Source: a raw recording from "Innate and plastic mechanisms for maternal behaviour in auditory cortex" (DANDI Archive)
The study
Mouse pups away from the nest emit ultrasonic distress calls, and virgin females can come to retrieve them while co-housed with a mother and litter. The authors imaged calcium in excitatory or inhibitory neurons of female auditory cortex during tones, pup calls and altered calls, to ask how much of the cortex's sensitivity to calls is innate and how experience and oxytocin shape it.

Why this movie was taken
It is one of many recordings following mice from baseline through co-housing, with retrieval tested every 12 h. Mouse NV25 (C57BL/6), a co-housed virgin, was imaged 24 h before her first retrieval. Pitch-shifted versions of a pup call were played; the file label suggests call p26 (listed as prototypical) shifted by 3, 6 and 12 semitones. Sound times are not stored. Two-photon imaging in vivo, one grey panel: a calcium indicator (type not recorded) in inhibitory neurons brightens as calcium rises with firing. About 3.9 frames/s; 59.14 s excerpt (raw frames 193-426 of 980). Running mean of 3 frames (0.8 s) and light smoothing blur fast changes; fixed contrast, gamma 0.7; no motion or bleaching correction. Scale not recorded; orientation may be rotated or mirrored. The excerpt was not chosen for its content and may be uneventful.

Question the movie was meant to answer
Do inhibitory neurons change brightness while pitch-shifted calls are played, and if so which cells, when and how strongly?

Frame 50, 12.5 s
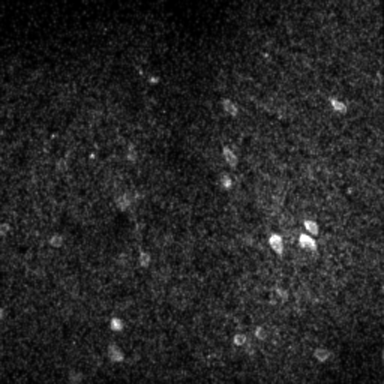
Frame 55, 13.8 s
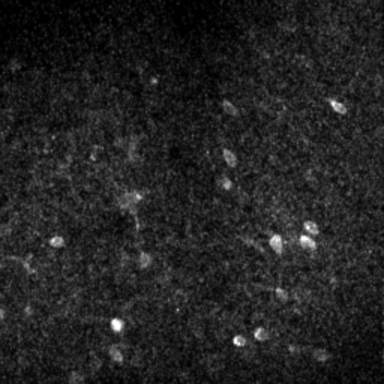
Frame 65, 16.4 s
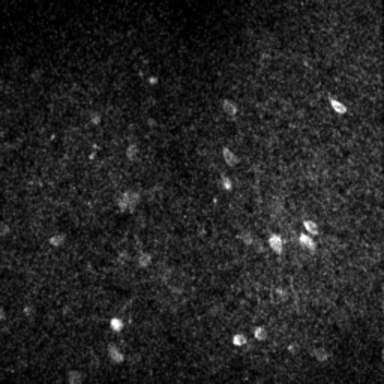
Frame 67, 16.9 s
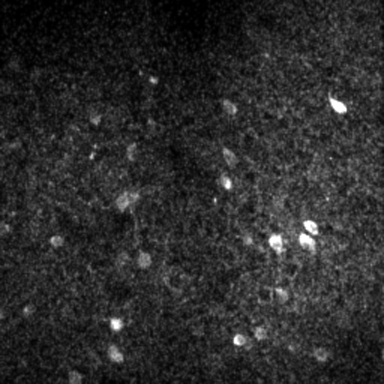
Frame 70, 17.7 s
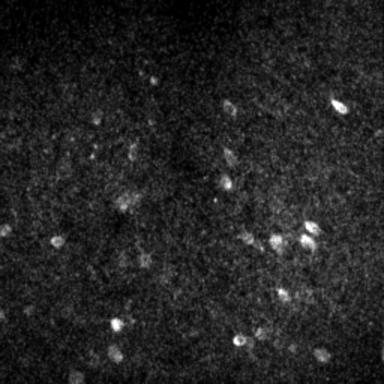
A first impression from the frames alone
The same right-to-left order of recruitment occurs twice, 30 s apart, but not in the intervening large surge. Seen: at 12.5 s the trio rises, then the two left processes light up at 13.3 s. At 42.8-43.8 s the trio rises, the thin process is clear at 43.8 s and the branched process is lit by 44.5 s. At 16.9 s most somata and the haze rise together, without a clear branched process. Inference: the network may have at least two kinds of shared event, one sequential and one nearly synchronous, perhaps from different drives such as sound and arousal. Caution: fine specks on the left, which may be calcium-insensitive, also weaken near 13.3 s and 43.8-44.5 s, so displacement may accompany the late phase.

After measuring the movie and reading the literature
Fine processes light up on hidden sound clock
In one mouse, a fine branched nerve-cell process lit up strongly four times in two recordings, each time just after a moment when a sound was probably played, while the apparent right-to-left order of activity was partly made by the microscope's scanning and did not hold up in the second recording.

Two tests that matter most cannot be run: sound times and playback order were not stored, and there is no record of movement. What follows about sound is inference from timing.

Seen: a branched process on the left, with a thin process beside the hazy cell, lights at both reported moments and at no other time in 232 frames (27.5 and 14.6 robust SD). In a second recording of the same field it lights strongly twice more, found with a mask drawn only from the first event (25.2 and 19.8 SD). At 16.9 s the local haze is almost as bright as near 43.8 s (0.70 against 0.75), yet the process stays dark (0.7 SD). None of the main movie's three off-schedule surges engages it. Larger displacements leave it dark, and in one event it lights while the reference specks are unchanged.

Recordings from three of three other mice repeat every 40 raw frames, 10.24 s. On that clock all four strong process events peak at phase 6-7. They follow multiples of 120 frames, and none of seven other expected times gives a strong response. The likely reading is a cycle of three sounds, matching three pitch shifts in the file label, with one mainly effective. Against this, a weak fifth event (5.7 SD with the same mask) follows a different step of the cycle, the main movie shows no 40-frame rhythm by itself (r=-0.08), and the grouping test was chosen after looking.

The right-to-left order is weaker. In six of six movies brain displacement registers earlier on the right than on the left, so the slow scan axis is horizontal and simultaneous activity will look right-first by about 0.15 s between the two haze regions. After correction both main events still keep 0.24-0.34 s at half-rise and about 0.4 s at peak and centroid, more than the other surges. That favours the first reader. But the two sister events, with the same process and phase, show 0.15 and 0.07 s at half-rise and -0.14 s at peak. At 43 s the right field was already rising early. Cell amplitudes at 13 and 43 s do not agree (r=-0.15). No stable sequence is shown.

The baseline recording shows no process event, but the focal plane there matches poorly (r=0.53), so this is a weak negative. Sound-evoked and ongoing events with different membership are known in awake mouse auditory cortex (PMC9534770). What remains is one process, one mouse and four strong events in an inhibitory-labelled field. The source paper could not be opened. Aligning all 980 frames of both recordings with the playback log would decide it.

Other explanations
1. A real right-to-left sequence. For: after scan correction both main events keep 0.24-0.34 s at half-rise and about 0.4 s at peak and centroid, more than any of three off-schedule events. Against: 0 of 2 sister events show it by peak or centroid. In the main movie the lag may come from overlap with an already rising right field at 43 s and different extent on the two sides of a vessel shadow (inferred). About 25%.

2. Displacement or focus shift reveals the processes. For: specks fall to 0.76 of median near 13.5 s and 0.78 near 48.9 s. Against: specks 1.01-1.08 at the onset of the 17.7 s sister event; equally low specks at frames 39-40 and the largest shifts show no process. About 5% as sole cause.

3. Sound-triggered movement rather than hearing. Untestable here; about 15%. Mice whisk to sounds (PMC13326863).

4. The process only reports strong local haze. For: the two largest haze peaks of the sister movie are also its process events, and the main movie's largest local haze peak is the 13 s one. Against: matched haze at 16.9 s (0.70) gives 0.7 SD, at 43.8 s (0.75) 14.6 SD. One matched pair, so about 10%.

5. Chance 30 s repeat. Against: sister movie and shared clock. About 3%.

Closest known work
Nearest, opened: PMC9534770, awake mouse auditory cortex; sound-evoked assemblies are sound-specific and distinct from ongoing population events. Same: on- and off-schedule events differ in content. Differs: up to 1,200 layer 2/3 neurons at 30 Hz with known sound times; not selected as inhibitory, no processes or pup calls in the passages read. Left as new: only the process-level example in an inhibitory-labelled field.
PMC7893178 (opened): rat AI ensembles, some stimulus-specific and others not; spikes, anaesthesia.
PMC13326863 (opened): spontaneous against sound-triggered whisking in auditory cortex; excitatory cells; relevant to rival 3.
PMC6201912 (opened): raster frames sample different parts at different times; same principle as the scan-skew test, in retina.
PMC8387235 (opened): auditory cortex call responses rise during co-housing; photometry and units.
PMC5614559 (not opened; abstract): heterogeneous tuning of thalamic axons; a possible identity for the process, untested.

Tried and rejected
- Bleaching and saturation: stable baseline, 0.02% saturated pixels.
- Mask circularity: redone with a mask from the 13 s event only; the other three events hold.
- Row/column noise did not settle the scan axis; strip-motion lag did.
- My earlier wording that right-first order does not separate the events was too strong: half-rise suggested it, but peak and centroid separate the main movie's two events from its other surges. The order then fails in the sister movie.
- My earlier wording "larger off-schedule surges" is narrowed: the 16.9 s surge is larger than the 13 s event on the right (0.79 against 0.29) but smaller on the left (0.44 against 0.79).
- Folding the main movie alone at 40 frames failed.
- First registration run failed on a software option, redone.
- Processing: the 3-frame running mean blurs timing equally everywhere and cannot create a left-right order or a process; raster scanning can create part of the order and does. The 59 s excerpts leave few events, and only 2 expected strong times each, so chance grouping is the excerpt's main risk.

